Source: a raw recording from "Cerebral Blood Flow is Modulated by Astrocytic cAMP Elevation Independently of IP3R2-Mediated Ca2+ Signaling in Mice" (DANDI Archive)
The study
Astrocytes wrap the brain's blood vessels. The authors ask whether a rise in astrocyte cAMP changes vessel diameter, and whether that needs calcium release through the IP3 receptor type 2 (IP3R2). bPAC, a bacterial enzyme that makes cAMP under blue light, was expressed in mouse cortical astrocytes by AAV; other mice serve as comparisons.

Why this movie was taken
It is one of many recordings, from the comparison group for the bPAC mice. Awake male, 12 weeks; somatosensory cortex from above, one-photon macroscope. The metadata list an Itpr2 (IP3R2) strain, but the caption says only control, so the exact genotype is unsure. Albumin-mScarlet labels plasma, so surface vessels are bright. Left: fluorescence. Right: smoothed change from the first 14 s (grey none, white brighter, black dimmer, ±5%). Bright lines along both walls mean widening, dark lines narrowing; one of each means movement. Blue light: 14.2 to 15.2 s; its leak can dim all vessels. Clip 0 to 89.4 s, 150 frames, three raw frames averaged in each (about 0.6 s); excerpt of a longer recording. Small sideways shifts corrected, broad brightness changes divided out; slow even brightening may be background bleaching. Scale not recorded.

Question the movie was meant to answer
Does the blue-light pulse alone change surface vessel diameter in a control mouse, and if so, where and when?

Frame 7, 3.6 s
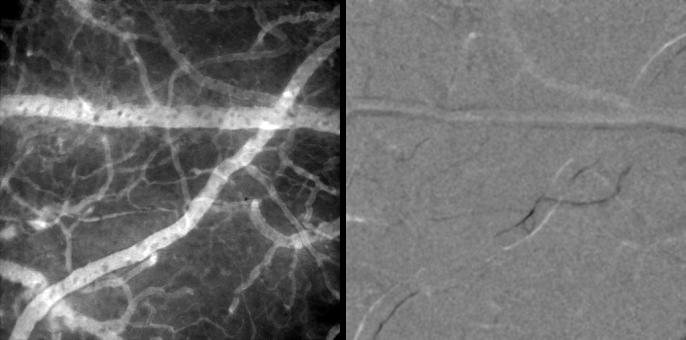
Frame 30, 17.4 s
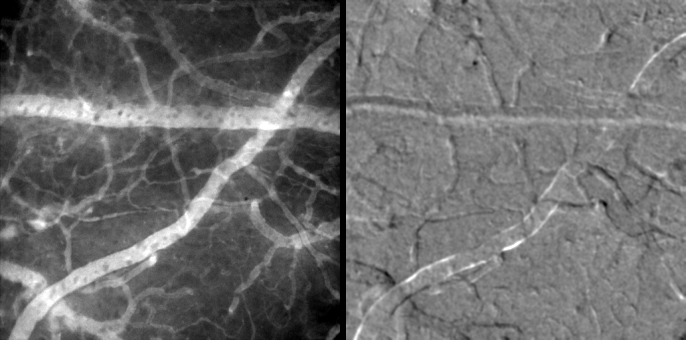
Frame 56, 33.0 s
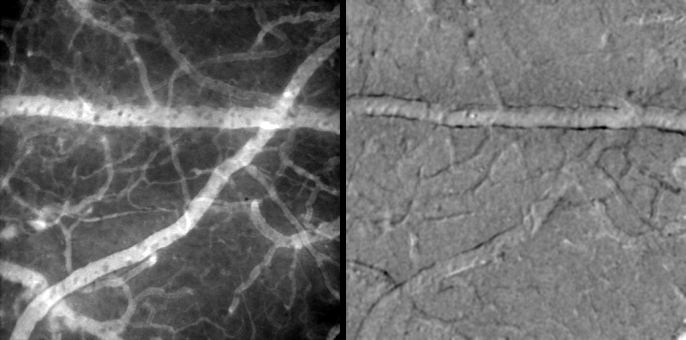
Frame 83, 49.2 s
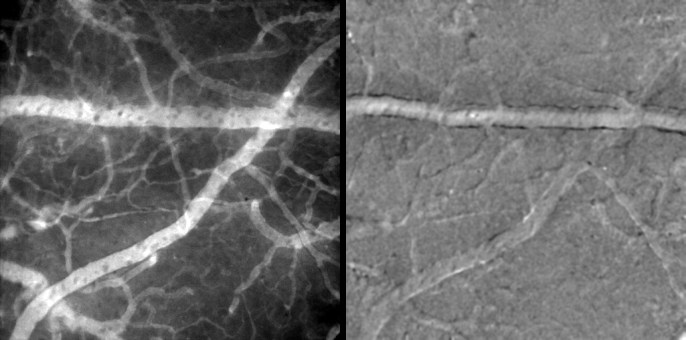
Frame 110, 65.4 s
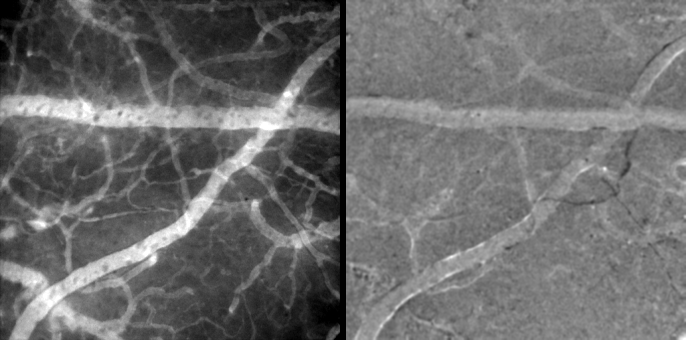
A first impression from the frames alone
Delayed, tens-of-seconds venous narrowing that begins after the artery has recovered. Frames: the kymograph shows dark lines along both venous walls from about 22 to 24 s, deepest near 30 to 40 s, fading by about 60 s, while lumen brightness swings throughout. The arterial dilation was over by about 18 s, so the vein does not follow arterial width. Known: veins have little contractile muscle. Inference: passive emptying or outside compression inside the closed skull after the arterial event. A serious alternative is sharper focus on the vein, which would also give dark edges and a brighter core.

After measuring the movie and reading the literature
One brain vein narrows after artery recovers
In one recording from one awake control mouse, a surface brain vein narrowed by about 5 percent for about 40 seconds, starting some seconds after a blue flash had briefly widened the neighbouring artery; whether the flash caused this is untested, and the dip was only partly repeated in a second recording of the same vein and not seen in two other mice.

The needed test, this vein without light, was not possible: no such recording was supplied, and pressure, breathing and movement were not recorded. What follows is therefore a confirmed observation in one vein (full in 1 of 6 recordings) with an untested cause.

A one-second blue pulse is followed by brief dilation of the diagonal artery: +15% at about 15.6 s, +2% by 18 s, with a small second rise at 22 s. A similar response in control mice was published with this method and attributed to startle.

The crossing vein stays near baseline until about 21 s, falls to about -6% at 33 s, remains near -4 to -5% until 54 s, recovers by about 65-70 s, and ends 2-3% above baseline. Both walls move inward by half a pixel, in all six segments. Half-maximum and steepest-gradient widths agree.

Focus is not the cause: wall blur rises slightly, tissue sharpness does not rise broadly, and simulated blur, sharpening or gain alters width by under 1%. Lumen brightness influences fitted width, but the dip remains at matched brightness.

Could processing make it? Averaging three frames cannot create a 40-second dip. Resizing leaves the shift subpixel, but it is consistent along the vein. The broad brightness division probably couples surrounding tissue inversely to the vein; the fit allows for gain and background, but raw data were not available. One-photon depth projection cannot exclude a tilt or depth change of the vein. The excerpt has only 14 s of baseline, so spontaneous fluctuation stays open.

The vein shares plasma-brightness swings with joining branches and not the artery, so it is probably pial. Pial veins were reported to dilate in locomotion.

Repeats are weak. The same vein in a second recording shows the lower wall stepping inward at 20-22 s to -0.6 or -0.7 px, but the upper wall moves only 0.2 px, recovery is slight and width was not measurable. Correlations between the movies are high, but slow artery-wall traces also reach -0.76, so they prove little. Of two other control mice, one had no clear light-evoked arterial response and well-fitted veins changed by under 1% until a later arterial dilation, when one widened by about 3%; the other did dilate its artery, yet its thick vessel only drifted slowly to -2%. In the main movie a tributary changed by 1% at most. The two bPAC movies were not measurable.

Verdict: real narrowing of this vein is likely (80%); a light or startle trigger is even odds; passive emptying, compression and active constriction cannot be separated. The nearest opened paper reports early, brief draining-vein narrowing at locomotion onset. What remains new is the late onset and long duration, in one mouse, with the source paper unread.

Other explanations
1. Spontaneous slow venous fluctuation that happened to follow the pulse: about 30%. For: 14 s of baseline only, later +2-3% overshoot, no comparable dip in two other mice. Against: the lower wall steps inward at the same time in the second recording.
2. Persistent optical change after the blue pulse (altered haze or bleached background): about 10%. It may explain much of rec_16130369, where outside brightness falls, lumen brightness rises and the shift hardly recovers. Poor for the main movie, where walls return and overshoot.
3. Processing: the broad brightness division probably makes tissue around the vein vary opposite to its lumen. Free gain and background in the fit, the gain simulation and the matched-brightness comparison argue against this making the dip; raw data were not available to settle it. About 5%.
4. Sharper focus on the vein: contradicted, about 3%. Tilt or depth change of the vein alone: not excluded, about 5%.
5. Plasma redistribution across the lumen: fast width swings anticorrelate with lumen brightness (r = -0.67), but the dip stays at matched brightness. About 5%.
6. Mechanism if real and triggered: active (for example adrenergic) constriction versus passive emptying or compression cannot be told apart here. Direct light action on the vein is also untested; one control mouse without a clear arterial response had no comparable dip, which does not decide it.

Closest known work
NEAREST OPENED: PMC11931294 (passages): at locomotion onset large draining veins lose blood volume, constriction shown in one example session, within 5 s and before the arterial increase; it cites sharp constrictions of large pial veins in awake mice and long-lasting dural constriction. Same: draining-vein narrowing around behaviour. Left as new: late onset, after the main arterial dilation, and about 40 s duration.
PMC10487464 (opened; passages): earlier study with the same labelling and thinned-skull macroscope. Control mice given 3 s of blue light showed 17.9 +/- 1.2% arteriole dilation, attributed to seeing the light and startle. Same: the arterial event. Differs: no venous response in the passages read.
PMC4181491 (opened; abstract only): in locomotion dural vessels mostly constrict (-11.2%), pial veins dilate slowly (+6.6%). Differs: opposite sign for pial veins.
PMC4764666 (cited): could not be opened.

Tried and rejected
Two-edge fits of the rec_16130369 vein were non-physical; single-wall tracking was used instead. A fit with a blur term gave about -2 to -4% after the pulse but with a doubtful 30 px baseline width and a large blur term, so it is not counted. Main lower-left vein: one wall only (-0.64 versus -0.02 px), not counted. In rec_16130369 that vein's same wall steps inward at the pulse and never recovers, which suggests movement or optical change. Main tributary: -1% at most in the dip. In rec_16130383 a noisy stretch (lower left) reads -1 to -3% with baseline sd 2.9% and starts with +4.7%, uninformative. Single-wall tracking of the main artery mistracked and missed its known dilation, though the method recovered the dilation in rec_16130369. bPAC fits were unstable. Two sharpness scripts failed and were rerun.

